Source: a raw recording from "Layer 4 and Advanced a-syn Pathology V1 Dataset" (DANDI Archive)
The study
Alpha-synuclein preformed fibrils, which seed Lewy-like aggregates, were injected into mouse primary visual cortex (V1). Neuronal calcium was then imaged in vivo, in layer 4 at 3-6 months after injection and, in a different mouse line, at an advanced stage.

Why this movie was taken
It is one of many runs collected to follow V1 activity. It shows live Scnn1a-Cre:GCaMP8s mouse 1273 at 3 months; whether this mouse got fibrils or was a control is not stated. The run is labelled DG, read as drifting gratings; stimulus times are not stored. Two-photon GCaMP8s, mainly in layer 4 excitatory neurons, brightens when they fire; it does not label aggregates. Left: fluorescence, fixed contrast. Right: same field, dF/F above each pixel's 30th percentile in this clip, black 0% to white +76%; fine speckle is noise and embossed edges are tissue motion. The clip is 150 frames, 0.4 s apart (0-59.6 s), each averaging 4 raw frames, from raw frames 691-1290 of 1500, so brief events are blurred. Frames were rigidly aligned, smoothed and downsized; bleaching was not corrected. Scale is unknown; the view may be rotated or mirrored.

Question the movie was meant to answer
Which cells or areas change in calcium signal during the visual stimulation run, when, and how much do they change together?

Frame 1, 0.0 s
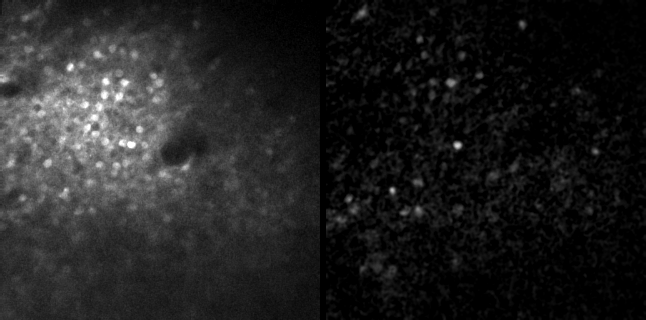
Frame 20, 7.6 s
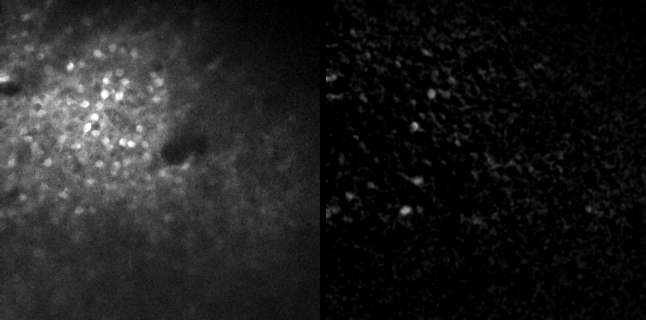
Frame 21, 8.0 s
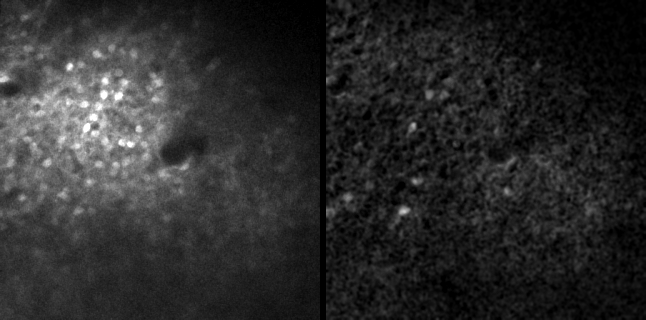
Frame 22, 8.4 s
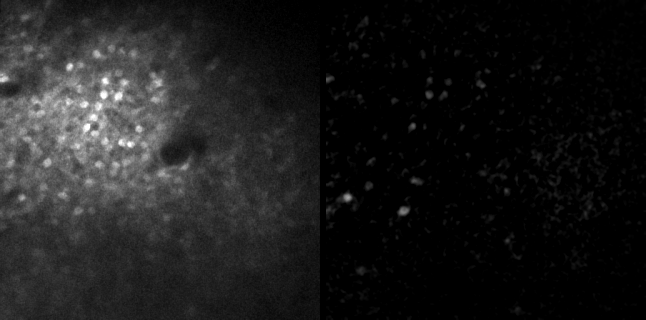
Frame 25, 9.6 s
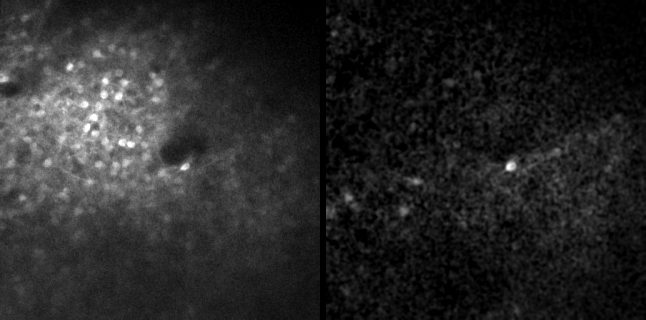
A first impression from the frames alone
Two groups of cells seem to take turns: A, B, A, B, with B's recurrence missed in the notes. Seen: set A is up at 0-3 s and returns in overlapping form at 34-47 s. Set B also returns. What look like the same upper-cluster and far-side-vessel somata light at about 15-17 s and again at 52-59.6 s. The vessel-facing edge soma shows at 15-20 s and at about 51-54 s. The haze region is active in both B periods (12.0-16.4 s and 50.4-52.0, 58.8-59.6 s). The core A soma shows no raised signal in sampled B frames. The order is not exact: the vessel-margin pair of 9.6-16.8 s does not return as strongly. Haze onsets at 12.0 and 50.4 s are about 38 s apart, and the A recurrences have roughly that spacing. Inference: this could be two co-tuned groups in a repeating grating sequence, two network states, or chance overlap of slowly active cells.

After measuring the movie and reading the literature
Cell groups re-light, but alternation is not established
In one minute of mouse visual cortex imaging some of the same nerve cells (8 of 14 in one group, 7 of 16 in another) light up again about 35 to 40 seconds later, but this is no more whole-population repetition than slowly changing activity can give by chance, and the activity passes through several patterns rather than swapping between two.

What could not be tested comes first: there is no grating log, no behaviour record, and only one minute of averaged frames. Tests of population recurrence that keep shared structure came out against the claim.

Layer 4 neurons here stay bright for many seconds in small groups, and some return. Three of three named cells of the proposed second group light at 15-20 s and again after 50 s with compact footprints at the same pixels. Outside the haze, 8 of 14 cells of the second group and 7 of 16 of the first returned, with three crossovers. So about half re-light and half do not. The haze also returns, 16% above its usual ratio to the core. Averaging or excerpting cannot place the same cells twice, but a short excerpt can make two visits look like a cycle.

The alternation is less tidy. The core cell of the first group is active from 0 to 8 s and again from 22 s, not 34 s. Its two periods are weakly alike (r 0.23), the second group's better (0.57, then 0.24), and another pattern fills 22-28 s. The second group's cells outlast the haze.

Population similarity peaks at 38.8 s. Shifting cells independently makes this look decisive; keeping shared patterns makes it ordinary (p 0.115-0.23). None of five other movies passes the matched test. Against this reading, the two groups' traces oppose each other more than under any shift, and the chosen windows beat 99.3% of rotations, though they were chosen on these data. Power is low: only a large injected alternation was found.

Six of six movies share a 4.0 s brightness rhythm in phase by raw-frame number. It could be the grating trial, but it is nearly uniform over each field, about 3-4% everywhere, so laser or detector modulation is equally possible. It does not establish stimulus drive. The haze, unlike the cells, follows image jitter (r 0.45), pointing to movement, arousal or motion artefact.

The nearest opened paper, PMC8376248, already reports reactivating ensembles in mouse visual cortex; greater correlation among similarly tuned cells is also known (PMC4338011). What is left as new is a two-group order in one clip of one mouse, unproven. No source paper was found and the mouse's treatment is unknown, so nothing here bears on fibrils. Verdict: real re-lighting of some cells; alternation and its cause untested. The decisive step is aligning all 1500 frames to the grating log.

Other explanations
1. Co-tuned groups under repeated or same-orientation gratings, about 22%.
For: a 4 s cycle on a shared raw-frame clock; main-movie similarity rises at block lags 9 and 10 (0.17, 0.13); haze falls at about 16.8 and 52.4-52.8 s, near trough times.
Against: no stimulus log; no common recurrence lag in the other movies; not above surrogates; the 4 s rhythm may be instrumental and so may not mark trials.

2. Behavioural or arousal state as main cause, about 15%; a likely contributor to the haze.
For: haze ratio correlates with residual jitter (r 0.45, 0 of 130 shifts as large; a second haze measure r 0.43, 2%); jitter peaks, 0.69, at 50-52.8 s.
Against: A (r -0.13, p 0.68) and B somata (r 0.05, p 0.84) do not follow jitter; B stays up at jitter 0.23 (53-57 s); jitter is also high (0.59) at 0-8 s with haze at 1.022. No running or pupil record.

3. Focus or tissue motion producing false cells, about 3% for the somata.
For: residual shifts 0.25-0.30 px SD, PC1-focus r -0.32, blur at 52 s.
Against: compact footprints recur while neighbours stay flat or go the other way. Motion could contribute to the haze.

4. Different neurons taken for the same: rejected for the 3 named B somata.

5. Processing. Averaging 4 frames and taking a 60 s excerpt blur events and limit the number of recurrences, and the excerpt choice could make two visits look like a cycle. They cannot put the same soma at the same pixels twice. The right panel's per-pixel baseline could exaggerate absence, but left-panel traces agree. No zero frame differences or monotonic fading. Saturation (29-34% of pixels in two A cells, 14% in the upper B soma) caps amplitudes, not on/off timing.

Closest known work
Nearest: PMC8376248 (passages opened): recurring ensembles in awake mouse visual cortex, spontaneous and during gratings, found from frame similarity and compared with shuffles. Same: groups of the same cells reactivate. Differs: layer 2/3, 5 min sessions, known stimulus, no fibrils. Left as new here: only the particular two-group order in one layer 4 clip, which is not established.
- PMC4338011 (passages opened): cells with similar preferred direction are more correlated during stimulation (awake r -0.14 with direction difference). Makes co-tuning ordinary; no A-B-A-B claim.
- PMC5519560 (passages opened): layer 2/3 neuropil is strongly grating-driven and carries direction information; no large haze patch with a boundary in the passages read.
- PMC4974656 (passages opened): weak spatial clustering of tuning in mouse V1, length about 40 um.
- PMC6971207 (passages opened): Scnn1a layer 4 cells imaged with gratings; different question and method.
- PMC8643497 (passages opened): fibril-seeded mice show more activity and whisking-related synchrony in somatosensory layer 2/3; treatment is unknown here, so no link can be made.
- PMC11015011 (abstract only): neurons activated and neurons inactivated by the same stimulus, a possible analogue of opposed groups.

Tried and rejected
- Cell-by-cell circular shifts: made 38.8 s look highly significant; too liberal because they destroy shared modes.
- Shifting each shared mode or randomising its phases: can retain a mode's own recurrence, so nearly blind to a one-mode alternation. Replaced by short-memory surrogates plus injection, which still have slightly less short-lag similarity than the data (0.24 v 0.37 at 4 s).
- Window-transfer test (r 0.62; no haze 0.58; named cells removed 0.55): best or near best of 75 rotations, p 0.04-0.053. Window-overlap rotation: 0.7%. Both suggestive but circular.
- Best-ABAB search: main 0.63, p 0.57; 0.61, p 0.42; weak power.
- 4 s rhythm as proof of stimulus drive: withdrawn after it proved nearly uniform over the field. An earlier phase-fold permutation test reached p < 0.05 in only 4 of 6 movies (rec_16239127 0.09, rec_16239391 0.11), and in rec_16239122 a 5.9 s component was slightly larger. Soma correlations 0.8 s apart showed no obvious break at the cycle boundary (not tested).
- Fixed grating order from the raw-frame clock: not testable, as fields differ visibly between the same mouse's runs.
- One script stopped at the haze Fisher test; jitter was rerun in checks, haze overlap was not.

